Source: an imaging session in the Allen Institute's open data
# Running favours flashes, and darkness switches on a few cells, in the middle layers of mouse visual cortex

When this mouse ran in front of a grey screen, the average activity of the cells recorded in its primary visual cortex did not change. When it ran in front of drifting stripes or a film, activity rose moderately. When it ran in front of flashing spots or pictures, activity rose three times as much. The effect of running on these neurons depended on what the eye was supplying.

The session also holds an accidental experiment. After the last stimulus the screen apparently went dark while the microscope kept recording. About one cell in twenty then switched on and stayed on, more active than in any minute of the preceding hour.

## The circuit and the experiment

Signals from the retina pass through the visual thalamus and enter primary visual cortex mainly in layer 4. The cells recorded here lay 338 to 418 micrometres deep, which probably means layer 4 and perhaps the top of layer 5. They are excitatory neurons carrying the calcium indicator GCaMP6s, which brightens when a cell fires. Activity is given as percentage brightening over baseline (ΔF/F), after removing the glow of the surrounding axons and dendrites, the neuropil.

Six planes were imaged six times a second in a five-month-old female mouse, as part of the Allen Institute's V1 Deep Dive. Many neurons showed up in several planes, so 1,297 outlines amount to about 639 distinct cells, each counted once here. Cells that rarely fire are easily missed, so all fractions refer to the more active ones.

The mouse had no task. It was head-fixed on a wheel and ran 13% of the time. Over an hour it saw two-second drifting gratings, either filling the screen or confined to a 30-degree patch, and 30 repeats of a 30-second film. It also saw sparse light and dark spots and natural pictures, both flashed about three times a second. Each kind came in two blocks, and there were five minutes of plain grey.

The basic responses were ordinary. The neuropil began to brighten about 0.08 seconds after a grating appeared. Of the cells, 74% followed the film reliably, 38% were tuned to full-screen gratings, 30% to the patch and 31% to particular pictures. The spots revealed a receptive field, the part of the screen that drives a cell, in 21%. All measurements below come from this one session, and other work is named as such.

## Running adds most during flashed images

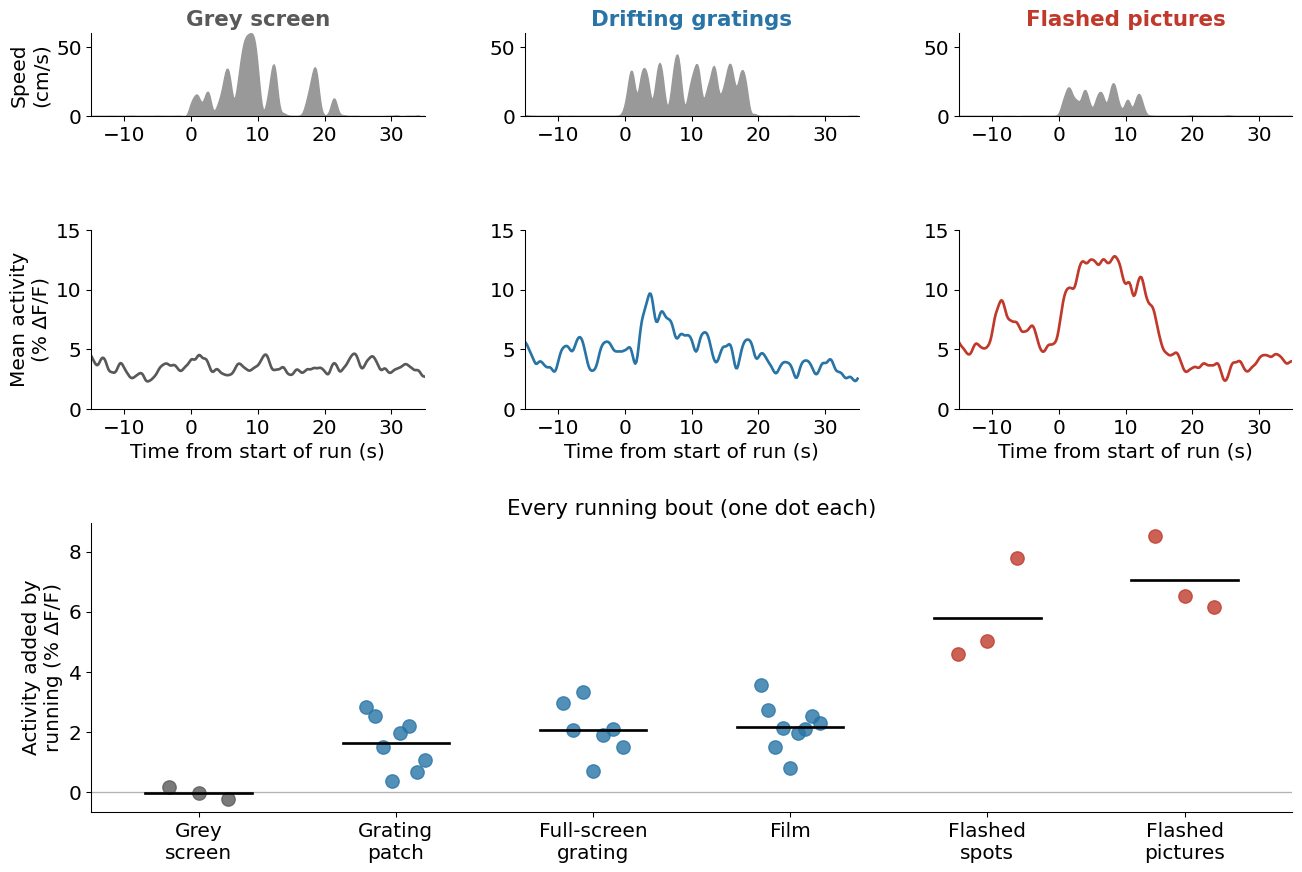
The upper panels show three example runs, and the lower panel shows all 33. The six runs during flashed spots or pictures raised mean activity by 6.4 percentage points of ΔF/F. The 24 runs during gratings or film raised it by 2.0, and the three on grey added nothing. The groups did not overlap: the weakest run with flashes added 4.6 points, and the strongest with gratings or film added 3.6. In terms of calcium events, the brief rises that mark firing, running multiplied activity by 2.6 to 2.8 during flashes, by 1.6 to 1.8 during gratings and film, and by 0.98 on grey. Leaving out the grey second between gratings raises their factor to about 2.

More cells took part during flashes. Running significantly excited 63% of cells during spots and 51% during pictures, against 26 to 34% during gratings and film. At most 5% were suppressed under any of these stimuli.

The mouse behaved much the same in each case. It averaged 14 cm/s during flashes and 13 cm/s during gratings and film, and its pupil area grew 1.9-fold and 1.7-fold, so running here includes the arousal that comes with it. On grey it ran faster still, with a similar dilation. The ordering held at matched speeds and with weaker or stronger removal of neuropil. Nor were flashes simply the stronger stimulus. At rest the film drove the population as much as the spots did, yet it gained less than half as much from running.

One result narrows the interpretation. A tuned cell's response to its favourite stimulus grew by a similar factor in both cases: 2.3 for spots, 1.8 for pictures, about 2 for full-screen gratings and 1.6 for the patch. What sets flashes apart seems to be how much of the population they engage during running, more than how far they amplify each cell's best response.

One possible mechanism begins before the cortex. In other work, locomotion strengthened thalamic responses to rapid change, and especially affected cells that respond briefly to brightening, although the cortical cells in that study showed no extra gain for fast stimuli (Aydın and colleagues, 2018). The thalamus's stronger response to fast stimuli in alert mice also depends on feedback from the cortex (Reinhold and colleagues, 2023). Flashes are rich in rapid change, whereas these gratings cycled only once a second. Layer 4 may therefore inherit an input that becomes quicker during running. This is a guess. The thalamus was not recorded, the stimuli differ in more than abruptness, and the sudden start of a grating gained about as much from running as its steady drift did.

## The boost fades, and on grey it cancels out

The extra activity waned while the mouse was still running. In the nine runs of about 20 seconds or more during visual stimulation, it fell from 3.7 points early in the run to 1.9 in the last eight seconds. Speed barely changed, from 17 to 15 cm/s, and the pupil stayed wide. In the longest, a 41-second run during spots, the boost fell from 7.9 to 1.9 points at nearly the same speed. Two runs during the film hardly faded at all. Adaptation to the stronger input could explain the decline, as could a neuromodulatory signal that peaks when movement starts.

The flat average on grey hides opposing changes. Running brightened 15% of cells and dimmed 22%, where chance would give 2.5% each. The population's mean could not tell running from rest, scoring 0.49 on a scale where 0.5 is chance and 1 is perfect. The pattern across cells could: the pattern that marked running during visual stimulation also identified it on grey, with a score of 0.99. With calcium events alone, only 7% of cells were excited and 9% suppressed, and the score was 0.75. That is still above chance, but slow signals clearly contribute, and these may include slight movement of the tissue.

Running thus seems to do two things. It shifts the balance among cells even on a blank screen, and it amplifies visual input when there is some. The absence of a net rise on grey differs from a study of layer 2/3, where running raised activity almost as much on grey as with gratings (Pakan and colleagues, 2016). Depth might explain the difference, though that study found layer 4 to behave like layer 2/3 with gratings and in darkness. The evidence here is only three closely spaced runs, about a minute in all.

## A small set of cells stays on in the dark

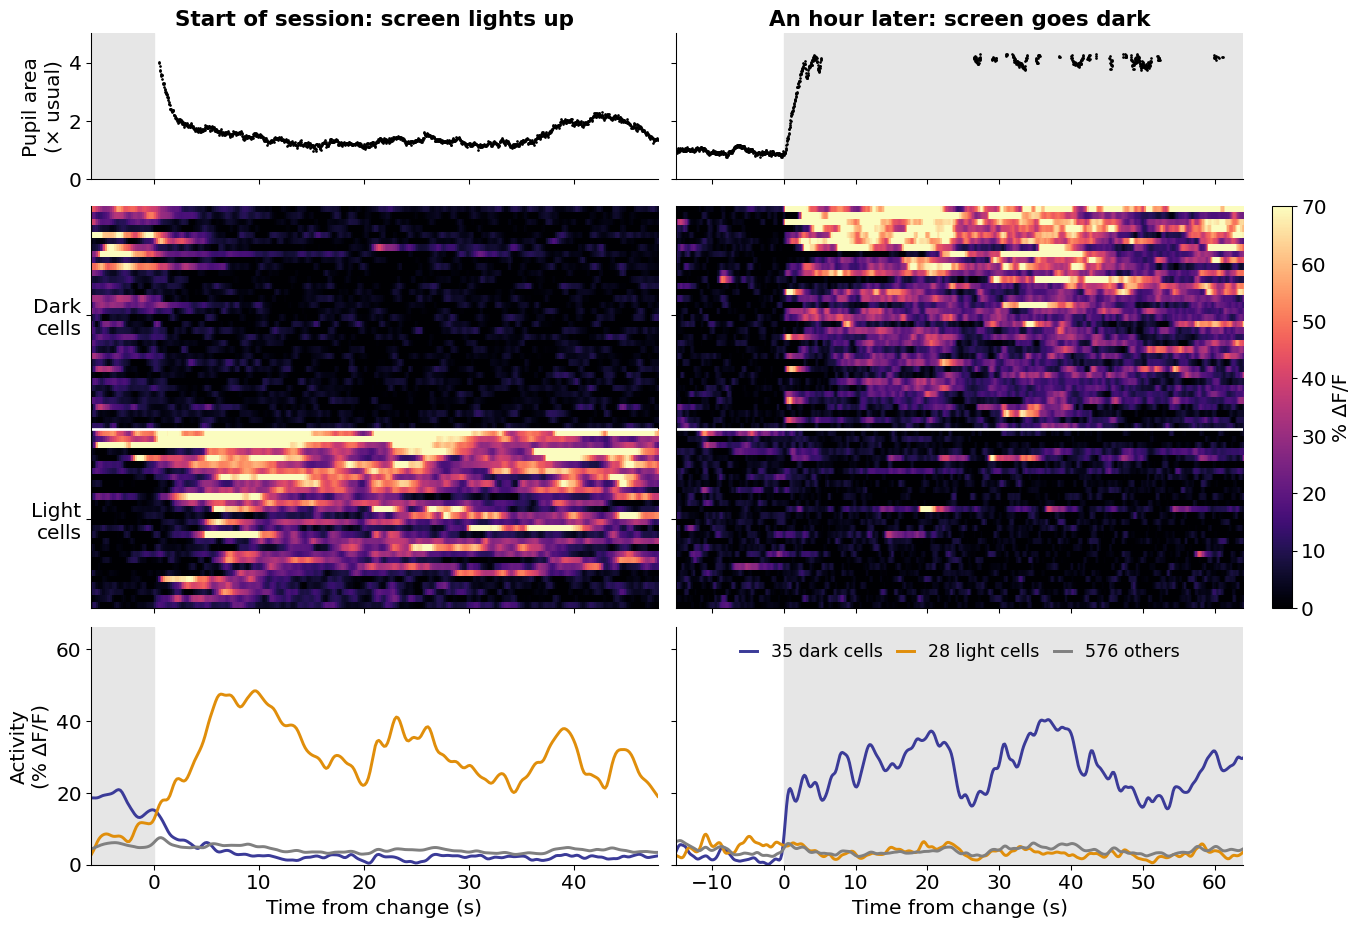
About eight seconds after the last film ended, the neuropil gave a brief burst and the pupil opened to 4.3 times its previous area, well beyond its size during running. The reverse had happened six seconds into the recording, when a very wide pupil abruptly constricted. Neither screen brightness nor running was logged at these times, but the simplest reading is that the screen lit up at the start and went dark at the end. Shading in the figure marks the inferred darkness, when the pupil could be tracked only intermittently.

Thirty-five cells, 5.5% of the population, were substantially more active in the final dark minute than in any minute of the stimulus hour. They averaged 27% ΔF/F, against 3% on grey. As a group they rose within a second, faster than the pupil opened, and were still active when the recording stopped 65 seconds later. The neuropil around them was no brighter than before, and most other cells carried on near their usual level.

Any minute will be some cells' best: a typical one was for 4 cells, and the most extreme for 29. The stronger evidence is therefore that the same cells responded on other occasions. In the six dark seconds at the start, an hour earlier, 17 of the 35 were unusually active, compared with 8% of the other cells. They also responded weakly on the 78 occasions when the eye was lost from view for at least half a second, presumably because it was closed or covered. They then rose by 1.5 points while other cells rose by 0.1, or by 0.8 against 0.2 with the mouse at rest. A wide pupil in the light did not single them out, since they then reached only 7%, like their neighbours.

A separate set of 28 cells had its most active stretch just after the screen lit up. As a group they built up slowly, peaked after 6 to 10 seconds, and returned to their usual level in about a minute and a half, by which time the gratings had begun. They are less certain than the dark cells, because the light came on only once, close to the start of imaging, and a few were already active beforehand.

The dark cells were scattered through the tissue and barely fluctuated together on grey. They were not simply detectors of dark spots: of the seven with a mapped receptive field, three preferred light spots. Most, 77%, also followed the film. They seem to be ordinary pattern-sensitive neurons that also report a large fall in overall light.

Sustained signals about light level are known to reach this pathway. About 40% of light-responsive neurons in the mouse visual thalamus keep firing through a step of light, helped by the slow photopigment melanopsin (Brown and colleagues, 2010). Such input could account for the slow light cells. A guess for the dark cells is that they receive sustained input from the retina's OFF pathway, or that steady light normally holds them under inhibition. Either way, a grey screen and a dark one leave this circuit in different states.

## A shift of the eye changes the response more than half an hour does

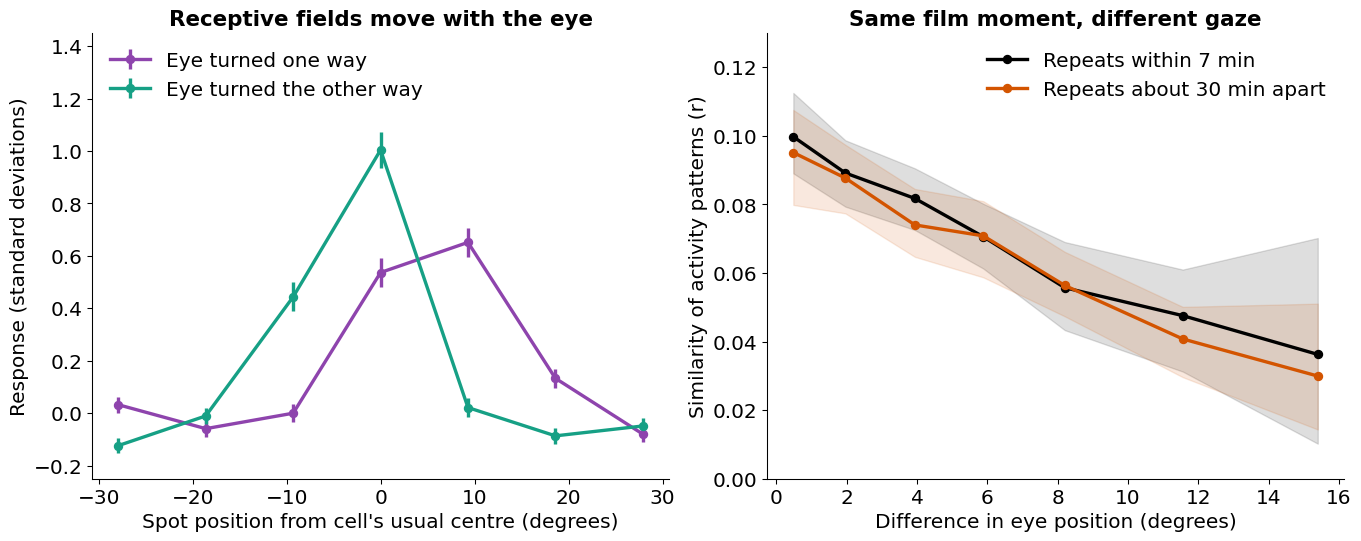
Although its head was fixed, the mouse moved its eye, mostly horizontally, over a range of roughly 14 degrees. Receptive fields moved with it. Between the two extremes of gaze during the spots, they shifted across the screen by one spot width, taken to be about 9 degrees. That shift also provides the approximate scale for eye position used here.

The same moment of film therefore did not always give the cortex the same input. With the mouse at rest and its eye within one degree of the same position, the population's patterns on two repeats correlated at 0.097. This is low because half a second of activity in single cells is noisy. With eye positions more than 10 degrees apart, the correlation fell to 0.042. The fall was the same when pupil size was matched. Time mattered far less: repeats within the same seven minutes correlated at 0.081, and repeats about half an hour apart at 0.078.

The gratings point to the cause. A change of gaze of more than 7 degrees lowered the similarity of responses to the small patch from 0.21 to 0.13. It left responses to full-screen gratings unchanged at 0.20. That is expected if the image is sliding across receptive fields, because a full-screen drifting grating looks much the same wherever the eye points. A general change of brain state should have affected both.

Gaze is still a modest part of the total variability. Only 6% of film comparisons involved differences above 10 degrees, and overall gaze cost about a fifth of the similarity between repeats. Knowing eye position barely improved predictions of a single cell's response.

## Enlarging a grating changes which cells respond

A grating extending beyond a cell's receptive field often weakens its response. This surround suppression was clear here. In the typical patch-tuned cell, the full-screen version of its best grating evoked only 31% of the patch response, or roughly half in terms of calcium events. Yet the population as a whole was no quieter with the full screen, because other cells took over. Of 240 cells tuned to the full screen and 190 tuned to the patch, 86 were tuned to both, modestly above the 71 expected if the two were unrelated. Noisy responses hide some of the overlap, but size mattered too: of cells tuned in one block, 53% were tuned to the same size in the other block and 27% to the other size.

Geometry explains part of this. Among cells whose place in the cortical map of the screen put them more than 15 degrees from the patch's centre, 15% were tuned to the patch and 42% to the full screen. But the exchange also occurred among the 223 cells that the map put within 10 degrees of the centre. There, 61% of patch-tuned cells lost more than half their response when the grating was enlarged, and 58% of full-screen-tuned cells lost more than half when it shrank.

Some of the direction code survived. A readout of direction learned at one size was 46 to 51% correct at the other, against 70 to 77% at the same size and 8% by chance.

In the upper layers, somatostatin-expressing inhibitory neurons are known to contribute to surround suppression (Adesnik and colleagues, 2012). At this depth, some suppression is probably also inherited from the thalamus. Cells that need the large grating may pool input over a wider area, although the wandering eye will also have weakened their responses to the patch.

## Stimuli share cells unevenly, and reading them takes many

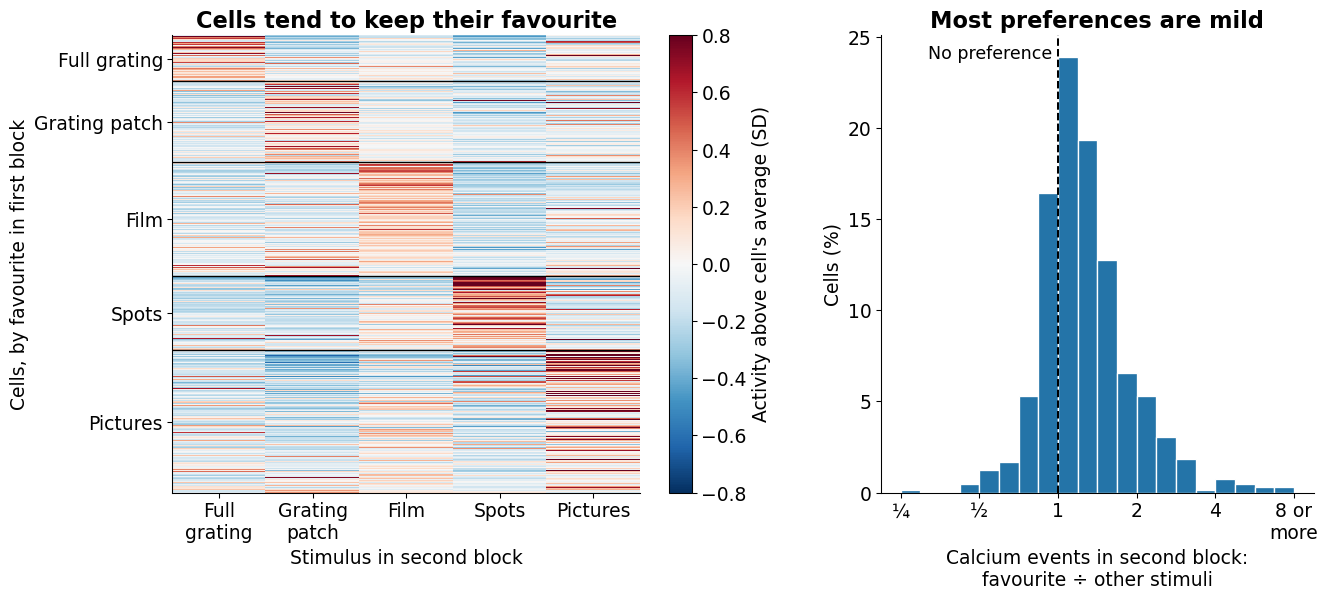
Cells had lasting preferences among the five kinds of stimulus. With the mouse at rest, 56% had the same favourite kind in the first and second blocks, which were 15 to 45 minutes apart. Chance would give 23%. Most preferences were mild, however. In calcium events, the typical cell was only 1.2 times as active with its favourite as with the other kinds, and 12% of cells exceeded twofold. In all, 91% responded selectively to at least one kind, and about two thirds to two or more. Among these active cells, one that ignores gratings usually responds to something else. A high firing threshold, applied to each cell's particular mix of inputs, could produce this pattern.

Information was spread thin. On trials it had not seen, a simple readout identified the current second of the film 40% of the time from 40 random cells, 74% from 160 and 88% from all of them. Grating direction needed about 160 cells to be right half the time. One picture among 118, shown for a third of a second, was identified 29% of the time from all cells, against under 1% by chance. The pictures came in two fixed orders, so neighbouring pictures helped: a readout learned on one order scored about 18% on the other. Every readout was still improving as the last cells were added.

## The stimulus sets the order, and similar cells fluctuate together

During the film, cells became active in a stable sequence spanning the whole 30 seconds. In 59% of them the peak fell within one second of the same moment in both blocks, against 8% by chance. Gratings gave a looser order. Strongly responding cells reached half their peak after a median of 0.6 seconds, most between 0.3 and 1.1 seconds, and their rank was only moderately repeatable, with a correlation of 0.35. These times include the slow rise of the indicator, and probably the wait for a drifting stripe to reach the right part of each receptive field. Neither order requires a chain of cells triggering one another.

At rest, cells varied largely independently from one film repeat to the next. The average pair correlated at about 0.01, and the strongest shared pattern carried under 3% of the variance. Removing neuropil also removes some shared activity, and with lighter removal the average correlation reached 0.05. Pairs that preferred the same film moments stood out, correlating at 0.056, against 0.007 for pairs with dissimilar preferences. A trace of this remained on the grey screen, at 0.017 against 0.003. Beyond immediate neighbours, distance made almost no difference, and allowing for gaze did not remove the effect.

The groups that act together here are thus loose, spatially intermingled and defined by what they respond to. Shared thalamic input or stronger connections between similar cells could bind them, and this recording cannot separate the two.

